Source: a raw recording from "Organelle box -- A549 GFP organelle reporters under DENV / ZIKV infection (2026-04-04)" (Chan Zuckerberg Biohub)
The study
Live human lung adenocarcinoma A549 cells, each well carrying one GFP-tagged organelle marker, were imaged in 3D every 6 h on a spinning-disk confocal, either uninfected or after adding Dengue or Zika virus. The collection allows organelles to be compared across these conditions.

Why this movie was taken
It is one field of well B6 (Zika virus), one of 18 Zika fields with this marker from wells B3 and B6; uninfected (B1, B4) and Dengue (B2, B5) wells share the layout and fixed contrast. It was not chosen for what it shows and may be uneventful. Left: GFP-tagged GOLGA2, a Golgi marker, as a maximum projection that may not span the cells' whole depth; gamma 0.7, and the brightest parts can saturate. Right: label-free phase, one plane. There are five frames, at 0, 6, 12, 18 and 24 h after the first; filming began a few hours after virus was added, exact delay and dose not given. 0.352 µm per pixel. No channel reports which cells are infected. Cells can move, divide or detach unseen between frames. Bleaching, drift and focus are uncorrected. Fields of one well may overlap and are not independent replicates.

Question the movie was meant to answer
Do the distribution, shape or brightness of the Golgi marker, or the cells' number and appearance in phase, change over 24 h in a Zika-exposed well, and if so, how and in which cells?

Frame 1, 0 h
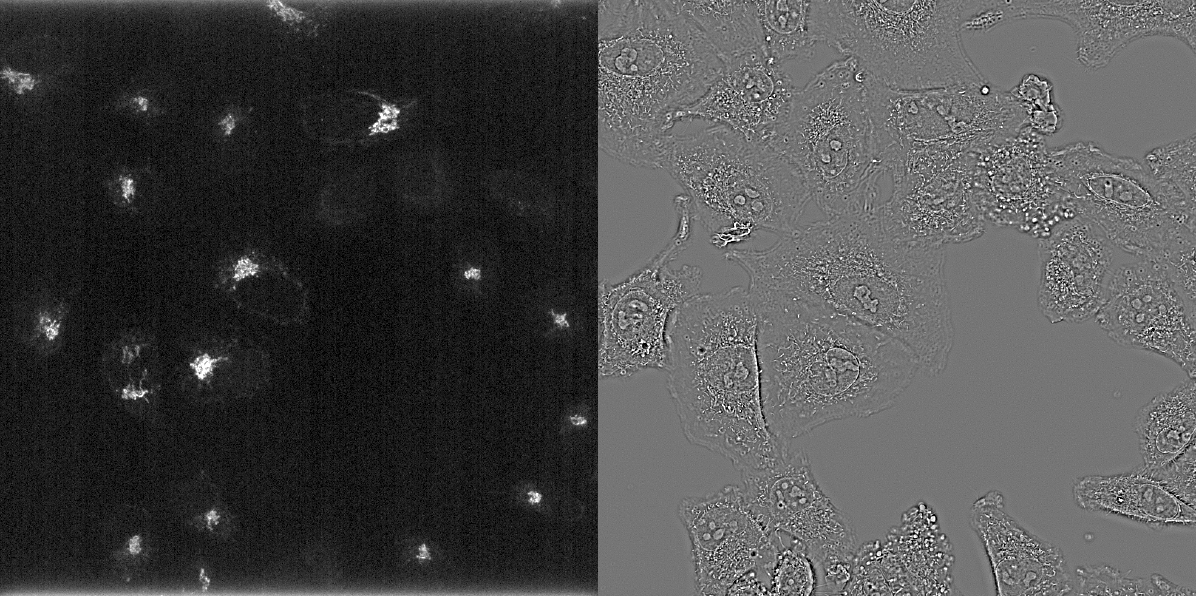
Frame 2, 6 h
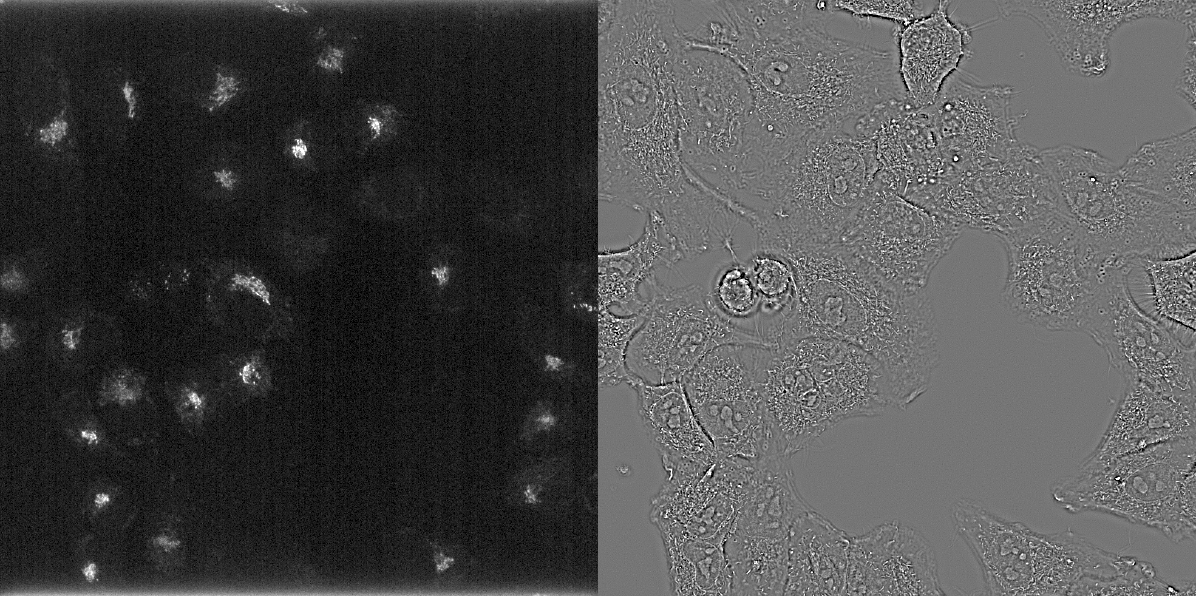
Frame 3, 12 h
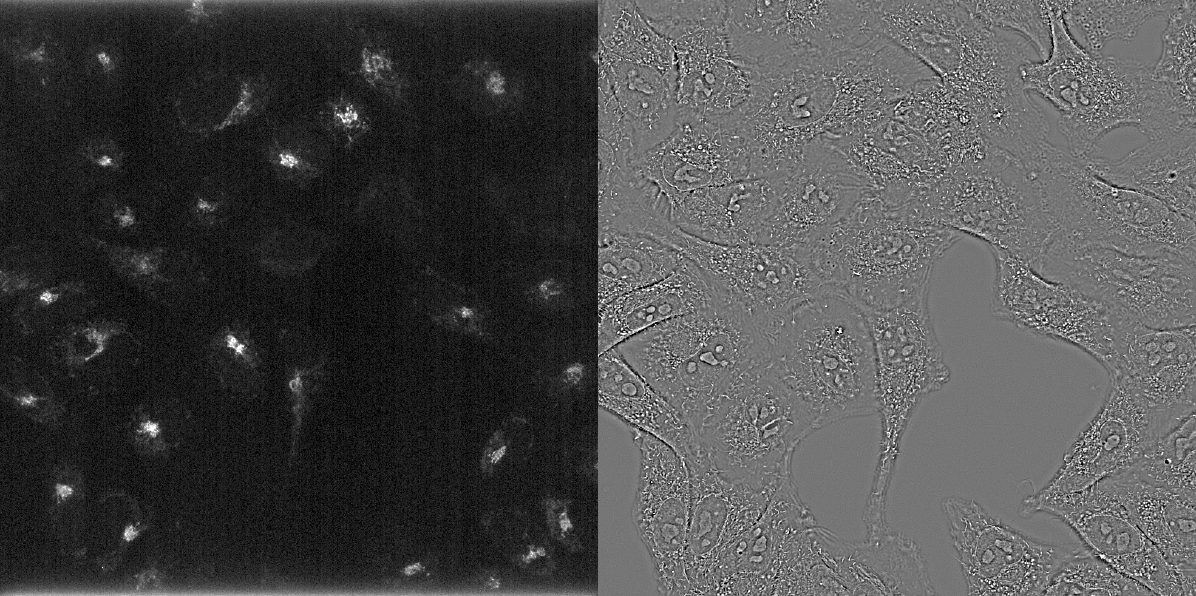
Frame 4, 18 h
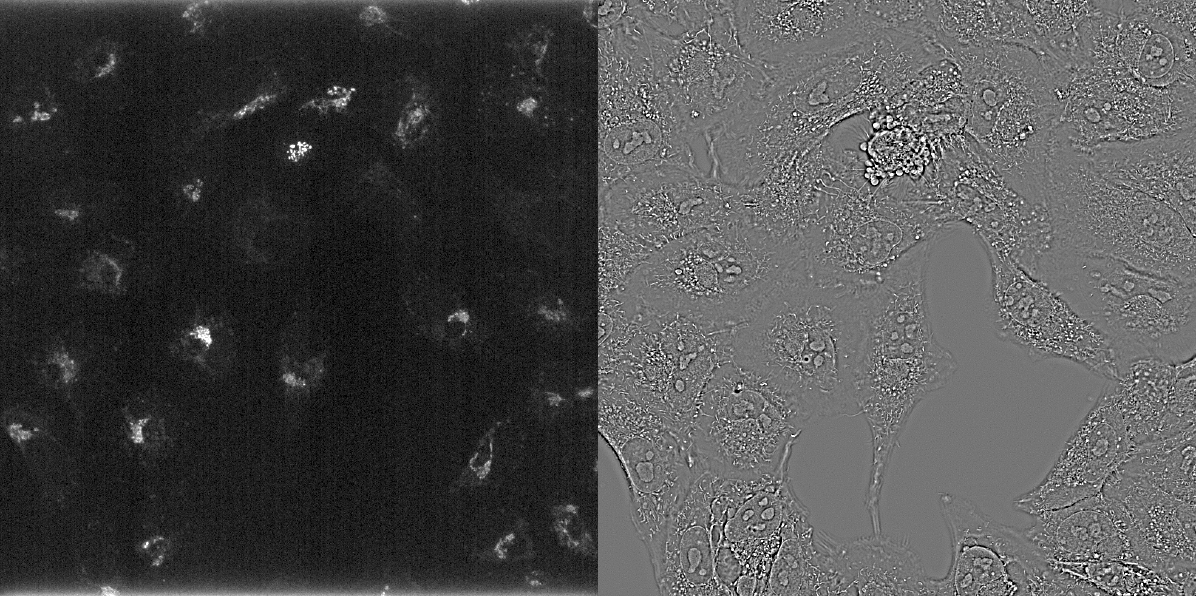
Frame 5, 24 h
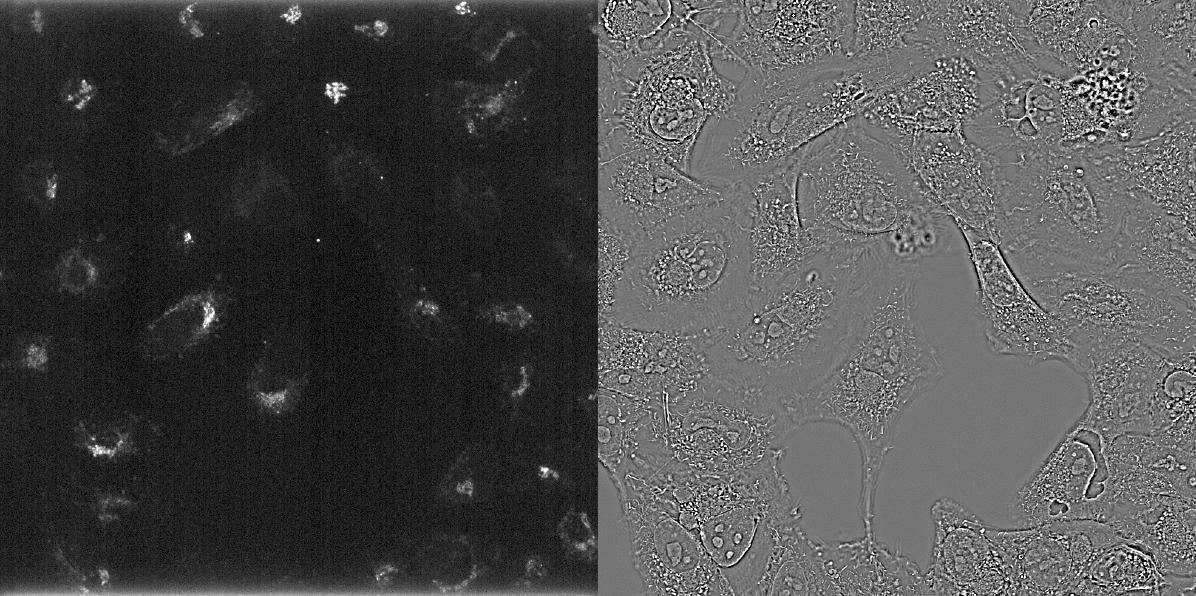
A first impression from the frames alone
Golgi wraps a rounded, nucleolus-free granular area beside an indented nucleus. Seen: compact GOLGA2 ribbons become arcs, rings or caps around a granular domain next to the nucleus. It is rare at 12 h and common at 18 and 24 h, and occurs in cells that are neither rounded nor blebbing. Established: Zika remodels ER near the centrosome, and Golgi can drape over that replication compartment. Inference: GOLGA2 shape may be a live, label-free proxy for infected cells. No infection marker confirms it, and compact ribbons in other cells could mark uninfected or late-infected cells.

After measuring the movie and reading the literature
Golgi opens into arcs in Zika wells
By 24 h in Zika-exposed wells, the Golgi of about a third of scored flat cells (14 of 40, against 0 of 30 uninfected) formed an arc or ring, as already published for Zika's replication compartment, but the round area it encloses could not be told apart by phase alone.

One half of this observation holds and the other does not. The Golgi marker changes shape in Zika-exposed wells. The round area that it is said to wrap, seen in phase, could not be recognised as Zika-specific without the Golgi picture: in 18 h frames I had not seen before, 4/32 Zika and 2/32 uninfected objects were called positive, and the phase and Golgi calls coincided in only three objects, probably two cells. Phase is a single plane and the crops were small, so the domain may have been missed, but this is the one available test of a label-free reading and it came out against it.

The Golgi change itself is firmer. In uninfected A549 cells the Golgi is mostly a compact clump. At 24 h, shuffled scoring of flat cells found arcs or rings in 14/40 in three Zika fields, 0/30 in two uninfected fields and 2/15 in one Dengue field; I had already seen the 24 h frames, so that scoring was only partly blind. The unseen 18 h frames gave 6/32 against 0/32, five of the six in one field. An automatic measure of open or irregular shape, with double detections merged, is similar to uninfected at 0 and 6 h, marginally different at 12 h, and then 37/78 against 8/60 at 18 h and 41/77 against 8/66 at 24 h. It persists at matched brightness. Cells within a field are not independent. A maximum projection can turn a tilted ribbon into an apparent ring, but the uninfected fields had the same projection.

In three selected cells of the main movie the arc encloses a rounded area without nucleoli next to a concave nuclear edge, and grows between 12 and 24 h. These were chosen by eye.

The likeliest cause is the virus's replication compartment with Golgi on its surface. That is already printed for Zika in SNB19 cells: mature in 23% of infected cells at 12 h and 79% at 24 h, a bean-like nucleus, and this same Golgi protein on its surface or core (PMC8699624). General Golgi stress is the main rival (PMC8648732), because many Zika Golgi objects are merely loose.

Untested are the identity of the enclosed area, whether the cupped cells are infected, and cause; no channel reports virus or endoplasmic reticulum. What remains new is a living A549 example of a known effect. The record reports no Golgi result.

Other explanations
1. General Golgi loosening or stress without a compartment inside (about 15%): reported for Zika and Dengue (PMC8648732); fits the many irregular Zika Golgi objects, the brightness fall (median peak 0.60 to 0.31) and the lack of a matching phase domain. Against: smooth rings denting the nucleus in selected cells.
2. Golgi following a nuclear lobe or neighbouring nucleus (about 5%): cannot be excluded cell by cell without a nuclear channel; uninfected cells scored 0/30 and 0/32 strict. Named examples lie outside a visible nuclear edge and lack nucleoli.
3. Early death or rounding (about 3%): blebbing cells are commoner in Zika fields; excluded in the 24 h scoring but not in the 18 h one.
4. Projection, density or processing (about 2%): a maximum projection can flatten a tilted ribbon or overlay two heights into an apparent ring, and phase is one plane that may miss the domain. This could make individual rings and could explain the poor phase match, but the same projection gave 0/62 strict arcs in uninfected fields over the two scorings. Display contrast is shared; bleaching dims but does not hollow. Field density was not modelled.

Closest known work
PMC8699624 (opened), nearest: Zika in SNB19 astrocytoma cells, immunostaining; compact toroidal ER viroplasm beside a bean-like nucleus; Golgi (GM130 = GOLGA2) goes from one unit to dispersed on its surface or core in 100% of cells with mature viroplasms; 12 to 24 h maturation; Dengue slower. Same: virus, protein, geometry, nuclear dent, approximate timing. Differs: A549, living, GFP tag, no viral marker. Left as new: only the A549 live-cell case.
PMC13517270 (opened): repeats Golgi on the Zika compartment; NS3 alone gives a similar structure.
PMC10754076 (opened): live imaging of perinuclear Zika compartments by ER clustering; no Golgi wrap in the passages returned.
PMC11496782 (opened): label-free phase contrast of JEV-infected Vero cells shows large perinuclear oval structures; different flavivirus, no Golgi wrap in the passages returned.
PMC8648732 (opened): Zika and Dengue expand or disperse GM130; no cupping in the passages returned.
PMC5915449, PMC8435300 (abstracts only): perinuclear Zika factory in Vero; Golgi barely visible by EM in infected glioblastoma cells.

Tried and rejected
Phase-only recognition of the domain: no separation from uninfected, though phase is one plane and small crops limit it; I did not run a positive control on the named cells, so it is weak evidence of absence. A closed-hole detector separated conditions poorly and missed visible open cups, so its low counts are not evidence. Folder other9 was already on disk and not opened by me (limit reached); its identity is unverified, so pooled figures in a check were recomputed without it. Unmerged solidity counts contained double detections, as the 18 h key showed; merged counts replace them. GFP dimming is not used as main evidence because bleaching and focus are uncorrected.

